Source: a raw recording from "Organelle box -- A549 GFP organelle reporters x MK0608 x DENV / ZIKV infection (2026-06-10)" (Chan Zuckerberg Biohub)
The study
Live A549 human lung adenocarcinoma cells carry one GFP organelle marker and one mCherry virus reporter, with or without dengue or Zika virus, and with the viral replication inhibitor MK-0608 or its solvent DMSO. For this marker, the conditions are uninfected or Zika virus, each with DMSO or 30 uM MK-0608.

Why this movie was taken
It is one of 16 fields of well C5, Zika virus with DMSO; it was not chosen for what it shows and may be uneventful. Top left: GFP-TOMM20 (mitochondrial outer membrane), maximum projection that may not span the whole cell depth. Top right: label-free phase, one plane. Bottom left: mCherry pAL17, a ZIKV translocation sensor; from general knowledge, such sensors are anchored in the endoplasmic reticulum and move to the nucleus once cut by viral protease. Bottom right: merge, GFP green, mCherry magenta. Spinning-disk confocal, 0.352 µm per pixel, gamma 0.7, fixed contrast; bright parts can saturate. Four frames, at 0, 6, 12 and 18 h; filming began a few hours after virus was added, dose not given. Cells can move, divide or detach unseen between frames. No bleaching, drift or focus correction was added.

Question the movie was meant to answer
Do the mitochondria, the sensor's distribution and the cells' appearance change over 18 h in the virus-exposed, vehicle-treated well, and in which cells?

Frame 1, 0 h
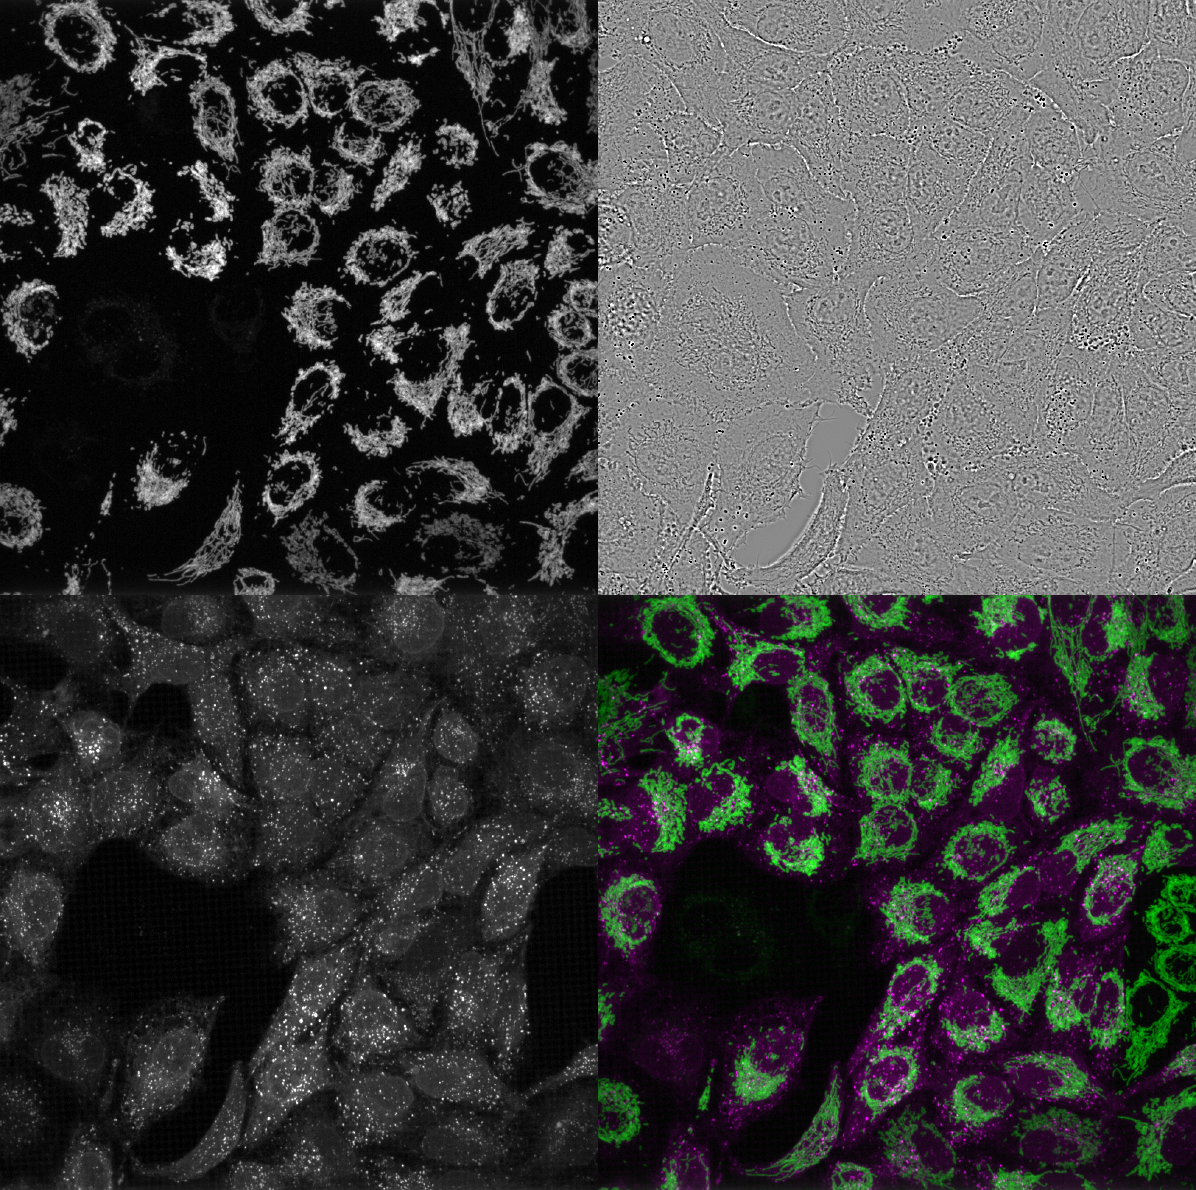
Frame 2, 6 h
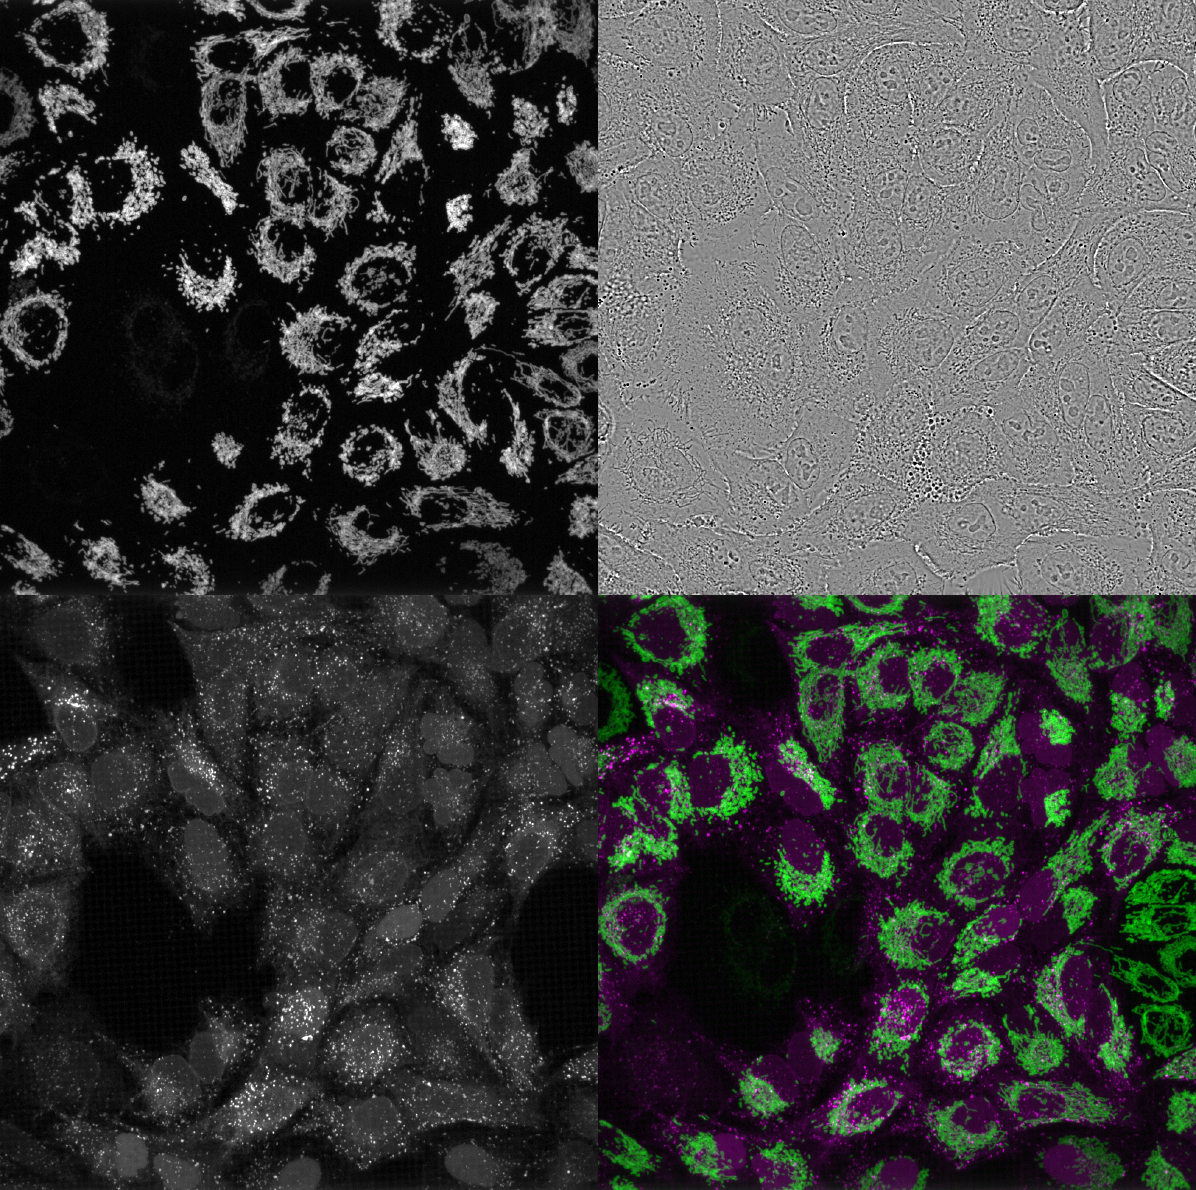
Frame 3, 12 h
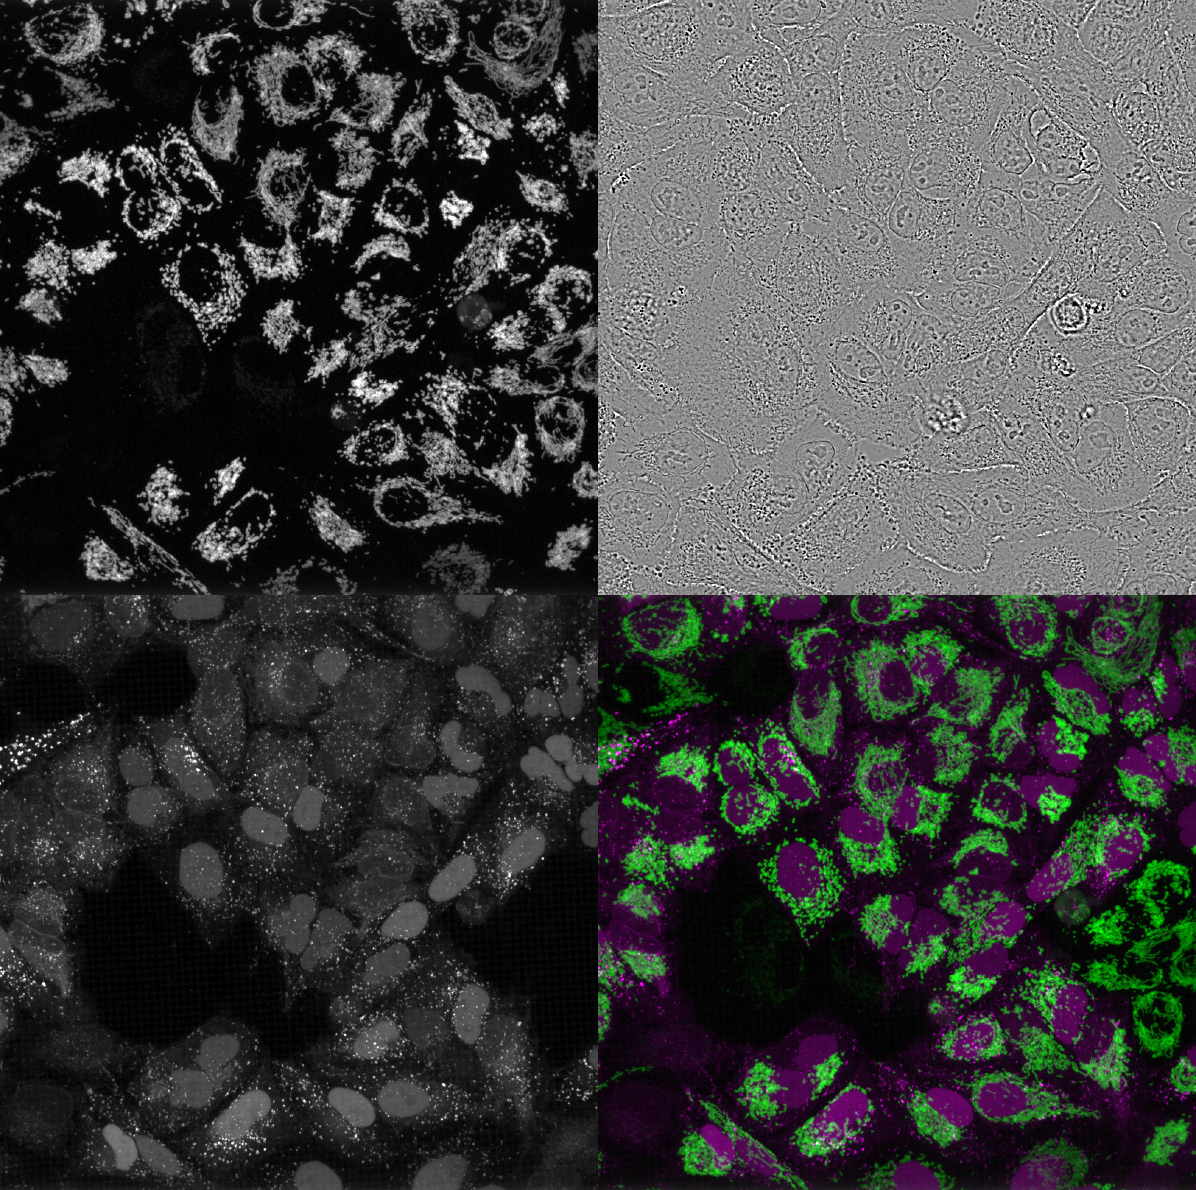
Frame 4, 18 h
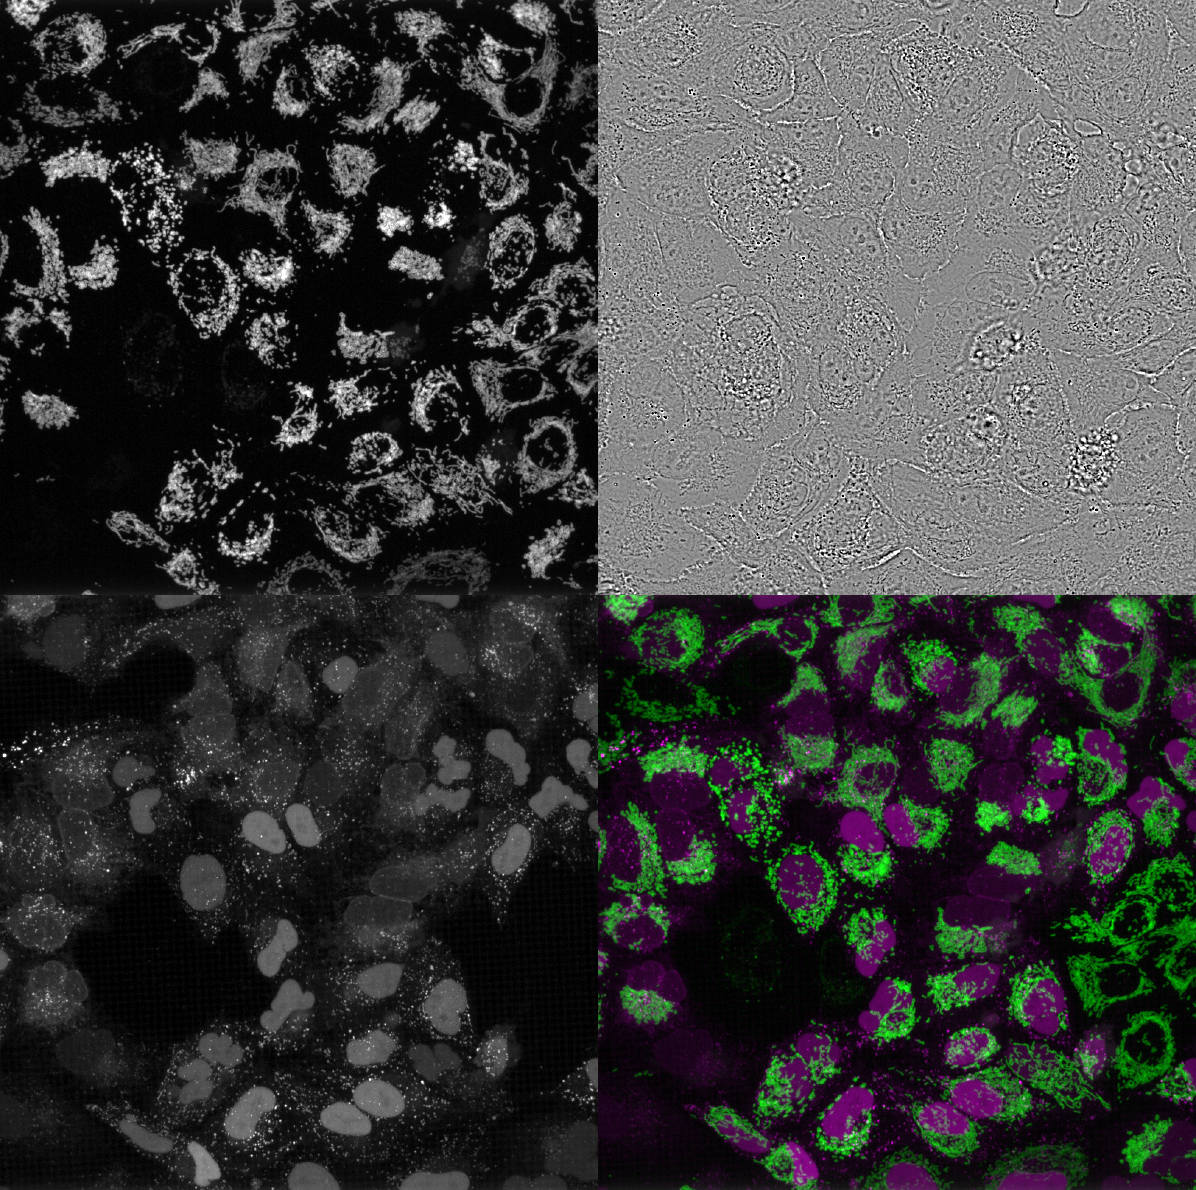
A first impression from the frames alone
Neighbouring beaded mitochondrial rings give way to one field of scattered, rounded mitochondria within six hours. Frames: at 12 h this neighbourhood holds adjoining beaded TOMM20 rings. At 18 h it holds one patch of separate, bright, rounded bodies spread through the cytoplasm, with coarse phase granules in or beside the same area. The adjacent ring cell keeps its arrangement. Identity across the gap is probable, not proven. Inference: late collapse with swelling and loss of anchoring to the cytoskeleton, perhaps vacuoles pushing mitochondria apart, or a pre-lethal stage that few frames would catch. This would be a step change beyond the general shortening.

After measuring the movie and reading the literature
One mitochondrial collar breaks up near Zika
In one pair of lung-cell nuclei in a Zika-exposed culture, the surrounding collar of mitochondria broke into about twice as many separate pieces within six hours, an extreme example of a fragmentation that rose in all four Zika fields examined and not in one drug-treated or one uninfected field.

The mechanisms offered for this event are either contradicted or cannot be tested. Swelling is not seen, the coarsest granules belong to another cell, and there is no marker for the cytoskeleton, the viral compartment or death. What remains is one well-measured event inside a broader trend.

At 12 h two adjoining nuclei each carry a beaded collar of mitochondria; at 18 h the same place holds separate scattered pieces. TOMM20 objects rise from 24 to 52 and the largest connected piece drops from 38-50% to 9-19%, at all thresholds tried, while the neighbouring ring stays. Total signal is unchanged. Blurring, dimming, noise or stretching the 12 h image does not reproduce it. Squeezing or blurring the 18 h image does lower its count, so spreading and sharpness contribute, and no z-stack was available to test projection. How far the mitochondria moved is uncertain: 1.0 to 2.5 µm with a merged nuclear mask, 1.9 to 2.25 µm for one nucleus measured separately.

The pieces are not wider (1.09 to 0.93 µm) or rounder. The coarsest phase granules sit on a third cell that lost its nucleus, although phase texture rose in the pair too. Both nuclei hold the sensor and became indented. That suggested a replication compartment pushing on nucleus and mitochondria, so I tested it across cells. It failed: in 128 sensor-bright nuclei at 18 h, fragmentation followed neither sensor brightness nor indentation, and in 69 matched nuclei the changes did not correlate. Seven of 69 lost more than half their connectedness; none met the full break-up-and-dispersal rule, and the pair's lower nucleus ranks second, not alone. Extreme fragmentation was found in 4 of 128 nuclei, two from this pair, and 0 of 34 in controls, too few to compare.

The milder trend is firm within its sample. In 4 of 4 Zika-plus-DMSO fields, windows of small separate mitochondria rose from at most 0.1% to 1.7-3.7%; the MK-0608 and uninfected fields ended at 0.00% and 0.14%. Median object size per nucleus fell in the same four fields only. All four share one well, so cause by virus is inferred, at about 70%.

There is no source paper. Zika-induced fragmentation is already published in neural cells (PMC7785723); WNV in A549 cells condenses mitochondria late (PMC13288479). What is left as new is one timed collar break-up in A549 cells: a new case of a known kind, of modest interest.

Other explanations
1. Pre-lethal state in the pair (about 30%, may add to the best explanation). For: a neighbour died in the same interval, nuclei shrank, phase texture rose. Against: TOMM20 is kept and sensor stays in outlined nuclei. Needs later frames or a death dye; neither exists.
2. Swelling, or vacuoles pushing mitochondria apart (about 10%). For: raised phase texture; vacuolating Zika cell death is cited in PMC7697661. Against: no widening; coarsest granules are on the dying neighbour.
3. Loss of cytoskeletal anchoring (about 15%, may be combined). No microtubule or vimentin marker; cannot be tested.
4. A different cell moved in (about 10%). For: six-hour gap. Against: matching nuclei and TOMM20 total, neighbours in place.
5. Recent or failed division (about 10%). For: one nucleus at 6 h, two at 12 h. Against as mitosis at 18 h: two sensor-filled nuclei.
6. Flattening, sharpness or projection (about 5% as sole cause). It contributes to the count (18 h image squeezed to 0.8: 34 objects), but a stretched 12 h image reaches only 28 and keeps its large connected piece. The projection may miss depth; no z-stack was available to test that.
7. Light or time in culture (about 5%). Controls imaged alike do not fragment. A well-to-well difference cannot be excluded.

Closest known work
Nearest: PMC7785723 (opened, passages): Zika fragments mitochondria into short rods and swollen puncta at 24 h in neural stem and SNB-19 cells. Same: virus, fragmentation. Differs: neural cells, fixed after staining, swelling. Left as new: live TOMM20 in A549 with one timed collar break-up; no new mechanism.
PMC13288479 (opened, passages): in WNV-infected A549, mitochondria are broad at 16 h and condensed on replication vesicles by 30 h; vimentin cage for WNV and ZIKV. Same cell line; mitochondria shown for WNV only and the opposite direction.
PMC10754076 (opened, passages): live imaging of flavivirus ER compartments converging near the nucleus; no mitochondrial scattering in passages read.
PMC12968617 (opened, passages): DENV/ZIKV vimentin rearrangement; none on mitochondria in passages read.
PMC7697661 (opened, passages): vacuoles and apoptosis in Zika-infected neural progenitors.
PMC13517270 (opened): NS3-driven compartment; no match for mitochondria or indentation.
PMC6598784, PMC10177070 (not opened): RSV causes perinuclear clustering.

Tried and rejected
First small-object score: dominated by edges and sparse areas. Disc counts with unnormalised mask: gave peaks in controls too (3 in D5_7, 1 in the uninfected field), including a dim tubular D5_7 cell; locally normalised mask used instead. Joint nuclear mask merged the pair at 12 h (solidity 0.851). Swelling: not found. Coarsest granules as the pair's vacuoles: rejected by overlay.
Added tests: per-nucleus association with sensor brightness, indentation and nuclear area, all null (N 128; p 0.44, 0.39, 0.09). Matched 12 to 18 h steps: 7 of 69 lost more than half their connectedness, none also moved outward by over 1 µm. The pair's lower nucleus (ratio 0.19) ranks second behind 0.11 and close to 0.21, so it is in the tail, not unique. Limits: bright-nucleus segmentation misses sensor-negative cells, picks up bright cell bodies in controls, missed the pair's upper nucleus at 12 h, and matches were not checked by eye. Five other sites followed by eye had no equally clean step.

